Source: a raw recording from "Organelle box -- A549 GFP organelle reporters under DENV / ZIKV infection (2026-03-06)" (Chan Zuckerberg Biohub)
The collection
Live A549 human lung adenocarcinoma cells, each well carrying one GFP-tagged organelle marker (MAP4, TOMM70, VPS35, ATG101, ATP1B3 or PEX3), were imaged in 3D every 6 h on a spinning-disk confocal, in two uninfected wells, one Dengue-virus well and one Zika-virus well per marker. It allows organelles and cell shape to be compared with and without infection.

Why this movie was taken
It is one uninfected control field (well A5; no virus added) for ATP1B3, a plasma membrane marker. Left, grey: GFP-ATP1B3, maximum projection that may not span the whole cell depth, gamma 0.7; the brightest parts can saturate. Right, grey: label-free phase of the same field, one plane, reconstructed from brightfield. 0.353 µm per pixel. Only 4 frames, at 0, 6, 12 and 18 h after the first frame; cells can move, divide or detach unseen between them. Contrast is fixed across the ATP1B3 movies; bleaching, drift and focus are uncorrected. No nuclear or infection channel is shown. Fields of one well may overlap and are not independent replicates. The field was not chosen for any event.

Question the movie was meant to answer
Without virus, what do the GFP-ATP1B3 signal and the cells' shape, number and arrangement look like over 18 h, and does anything change?

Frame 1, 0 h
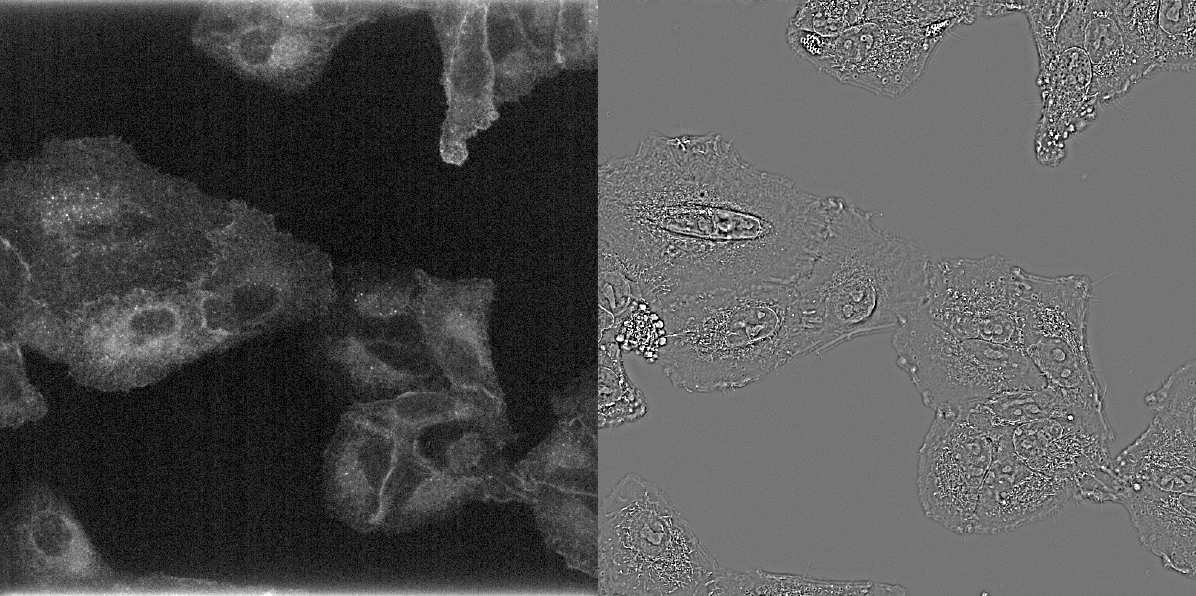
These are A549 lung epithelial cells growing as islands on open substrate, with GFP on ATP1B3, the β3 subunit of the Na,K-ATPase. From other work, β subunits bind the catalytic α subunit in the ER, help it fold, and only the assembled pair leaves for the Golgi and plasma membrane [PMC8192048]. There the pump exports three Na⁺ for every two K⁺ imported, supporting membrane potential and cell volume. The marker therefore reports both the cell surface and protein in transit, though not pump activity. With no virus added, this field tests how much these cells change on their own over 18 h.

The cells are mostly spread and attached, covering about half of the substrate, with room to migrate and divide. The left and central islands already touch through a thin sheet, while the upper group stands apart. ATP1B3 lines many cell–cell contacts, where two membranes meet and are seen edge-on, and spreads faintly across the flat cell surfaces. Nuclei exclude it, but some cells also carry a perinuclear rim, haze and puncta, probably ER, Golgi and endosomal pools. Its level varies between neighbours, perhaps through expression or cell thickness. The very large left cell seems to hold two nuclei pressed together along a thin seam, so it is probably binucleate. One upper cell narrows from its nucleus to a beaded, ATP1B3-rich tip, which could be a retracting tail or a leading end. A cluster of refractile globules beside the left island could be a dying cell or its remains. No cell is clearly rounded for mitosis.

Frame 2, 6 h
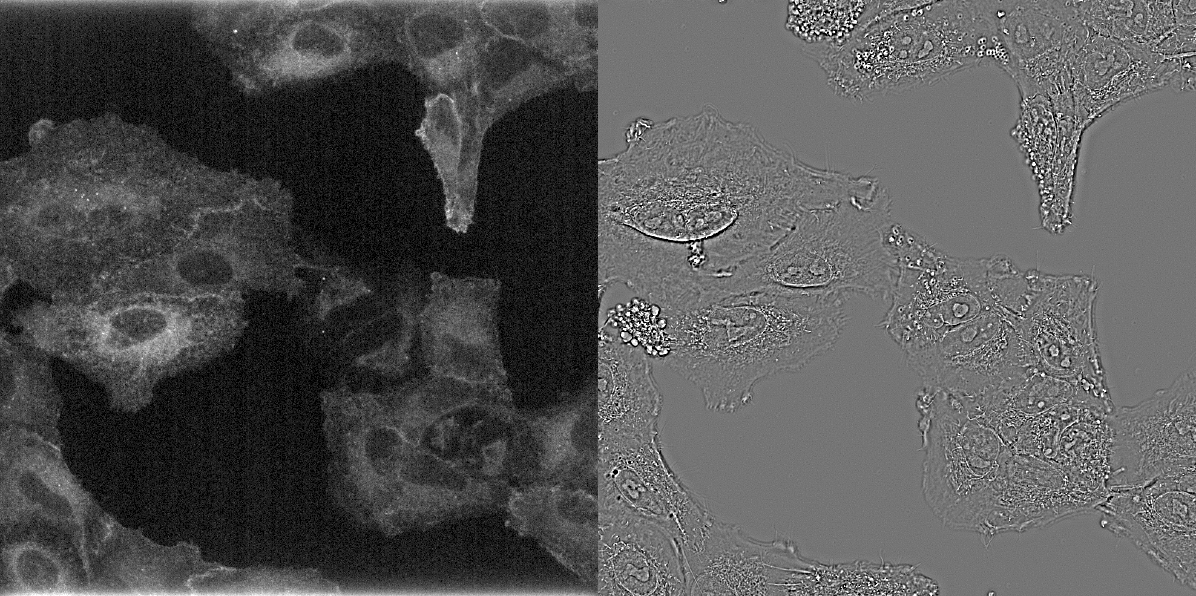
Without virus, these cells are motile and keep rearranging their contacts. In the left island, the cell with the strongest perinuclear ATP1B3 pushes a broad lobe into open substrate, probably by actin-driven protrusion, while its right-hand neighbour now lies along its upper side. ATP1B3 lines their new, longer border, so the marker stays at the junction as the membranes re-form it. That cell keeps its ring of internal ATP1B3, consistent with a continuing ER–Golgi pool, though focus could sharpen it.

The narrow upper tip now reaches about 24 µm farther into free space, and the nucleus of the ATP1B3-outlined cell behind it lies about 15 µm farther forward. If this is the same cell, its whole body is advancing, so the tip was a leading end rather than a retracting tail. A second slender cell runs alongside it, so the cells go out together. Cells now fill much of the lower-left corner and touch the left island, most likely by spreading and migrating in from outside the field, although unseen divisions could contribute. Cell cover rises from about half to about 62% of the field.

The left and central islands stay in contact, partly through a thin ATP1B3-rich strand. The refractile cluster stays in place with little ATP1B3 of its own, supporting dead remains. Another globule-filled body at the upper edge may be a dying cell, so some deterioration can occur without infection.

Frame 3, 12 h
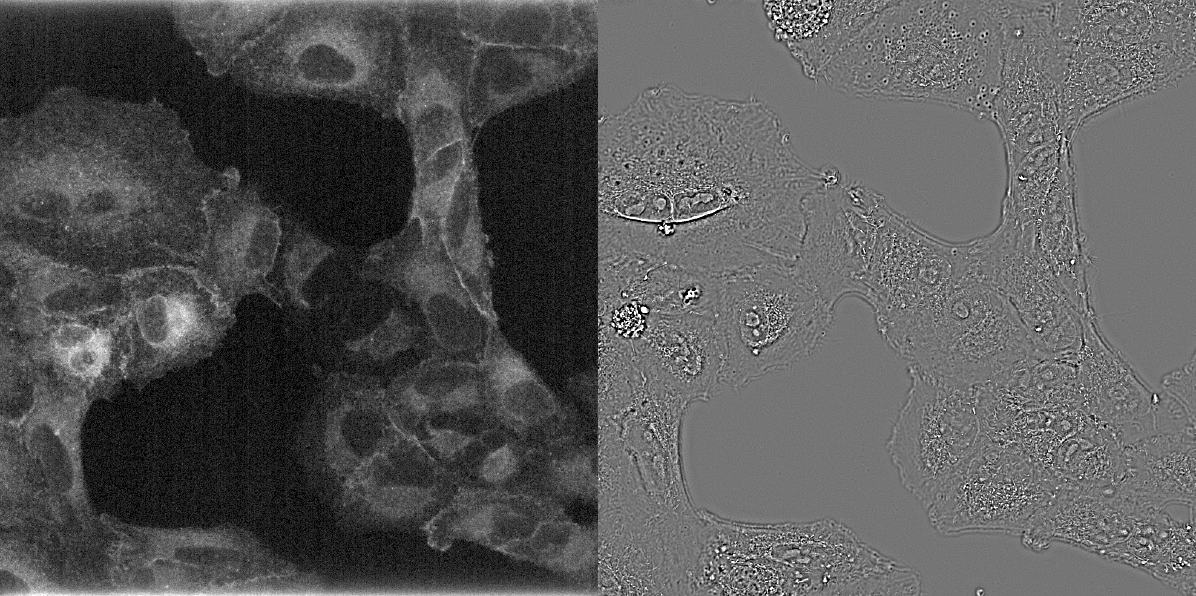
The upper group, until now separate, has joined the other islands, so the cells form one connected network. The protruding upper cells have crossed the gap and met the central island, forming a multicellular bridge in which several nuclei are visible, so it is no longer a thin process. ATP1B3 sharply lines the borders inside it, showing that the marker occupies the contacts there. The bridge's smooth, concave free edges suggest actomyosin tension between anchored ends; in other epithelia, purse-string contraction is favoured at concave edges and crawling at convex ones [PMC12527913]. The left island keeps its earlier contacts with the central and lower-left cells, and smooth arcs now span them. Cells cover about 71% of the field.

Where one cell with strong internal ATP1B3 had pushed out a lobe, two smaller, compact cells now carry strong perinuclear signal and the lobe is gone. The peak of each pool is about a third brighter than the single cell's, perhaps partly because compact cells stack more membrane into the projection. The smaller cell shows two ATP1B3-rimmed nuclear profiles, possibly a lobed or re-forming nucleus. They may be daughters of an unseen division, though a neighbour moving in or a change in expression is possible.

Phase shows cells filling parts of the central island that look nearly empty of ATP1B3, so weak signal there reflects low expression or sampling depth, not bare substrate. The refractile remains persist without obvious spread of death.

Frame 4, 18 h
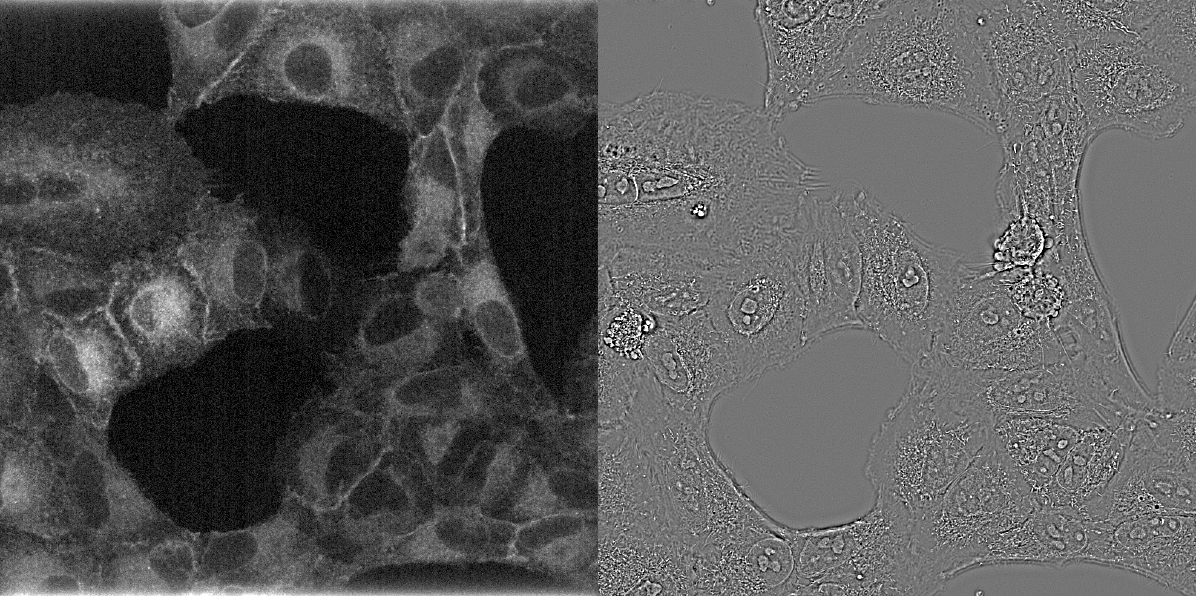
The cells have continued to close up the open substrate, now covering about 79% of the field: the lower-left cells join the central island, turning the bay between them into an enclosed hole, and the large left cell has reached the upper group, closing off a second. The smooth, arched lower-left margin suggests tension across neighbouring cells, with spreading and migration probably narrowing the gap.

The two strongly expressing cells remain neighbours and now share a sharp ATP1B3-lined border. In each, the internal signal gathers mainly on one side of a single oval nucleus, consistent with a juxtanuclear Golgi–ER pool. The smaller cell's two nuclear profiles of 6 h ago are now one, as if a lobed nucleus had smoothed or is seen from another side. Their lasting resemblance fits the sister-cell idea without proving it.

In the lower bridge, two refractile, blebbed bodies have appeared side by side. They are nearly equal in size, about 17 µm across, with fine fibres running out to the substrate, and both keep ATP1B3 at about the level of ordinary cells. A pair finishing division therefore fits at least as well as two dying cells: mitotic cells stay tethered by retraction fibres [PMC7614879], and blebbing occurs in both cytokinesis and apoptosis [PMC6933522]. The globule-filled body at the upper edge is gone, perhaps detached, while the left remains persist.

Over 18 h, then, uninfected cells change arrangement and sometimes deteriorate, but ATP1B3 keeps its border and internal pools, without an obvious field-wide loss.

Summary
ATP1B3, the Na,K-ATPase β3 subunit, belongs to a family of β subunits known to assemble with α in the ER and travel with it to the cell surface [PMC8192048]. Here its GFP signal occupies many cell–cell borders, flat cell surfaces and perinuclear pools, while nuclei exclude it. It reports where the subunit is, not whether the pump works.

At 0 h the A549 cells form islands covering about half the field; the left and central ones already touch, and the upper group stands apart. By 6 h they have protruded, slid past one another and re-formed contacts lined by ATP1B3, while cells fill the lower-left corner and meet the left island. By 12 h the upper cells have bridged to the central island, and all the islands form one network. Two compact cells with strong internal ATP1B3, perhaps sisters, occupy the place of one such cell. By 18 h further contacts enclose two gaps, while others stay open at the field edges. Smooth, concave margins suggest actomyosin tension, although actin and myosin were not labelled. Refractile remains persist beside the left island, and two blebbed bodies, dying or just divided, appear in the bridge.

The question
This movie partly answers it. Across all four frames, uninfected cells keep ATP1B3 at borders and in internal pools, with marked differences between neighbours and no field-wide loss: the typical signal over cells is nearly level. Their arrangement changes most, from islands (0 h) through bridging (12 h) to a sheet with enclosed gaps (18 h). Cell cover rises from about 51% to 62%, 71% and 79%, and one further uninfected field from each well also fills in. More cells are visible, but division cannot be separated from entry at the field edges. Shapes vary from spread to compact. Globule-filled or blebbed bodies (all frames) show that such changes need not mean infection. One field with 6 h gaps cannot establish rates, and sampling depth, focus and bleaching limit intensity comparisons.

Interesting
1. The very large left cell has two nuclei pressed together along a thin seam, visible in phase from 0 h and as two ATP1B3-poor profiles from 6 h. It is probably binucleate, perhaps after an earlier failed cytokinesis, and it still spreads and makes contacts. A single deeply folded nucleus is less likely. Confidence is moderate. A DNA label, lamin label and frequent 3D imaging would distinguish these.

2. The two strongly expressing cells gather internal ATP1B3 beside their nuclei while also lining a shared border (18 h). Unassembled subunits are known to be held in the ER [PMC8192048], so high inherited expression could exceed assembly with α subunits. The pattern is clear, but the cause is a guess. Golgi and ER markers, α-subunit staining, surface biotinylation and lineage tracking would test it.

3. The two blebbed bridge bodies at 18 h are alike in size and retain ATP1B3, whereas the persistent left remains add no distinct signal over the cells beneath. They could be a pair finishing division, or recently dying cells with membrane still present. Confidence is low. Annexin V, a caspase reporter, a DNA label and imaging every few minutes would tell.

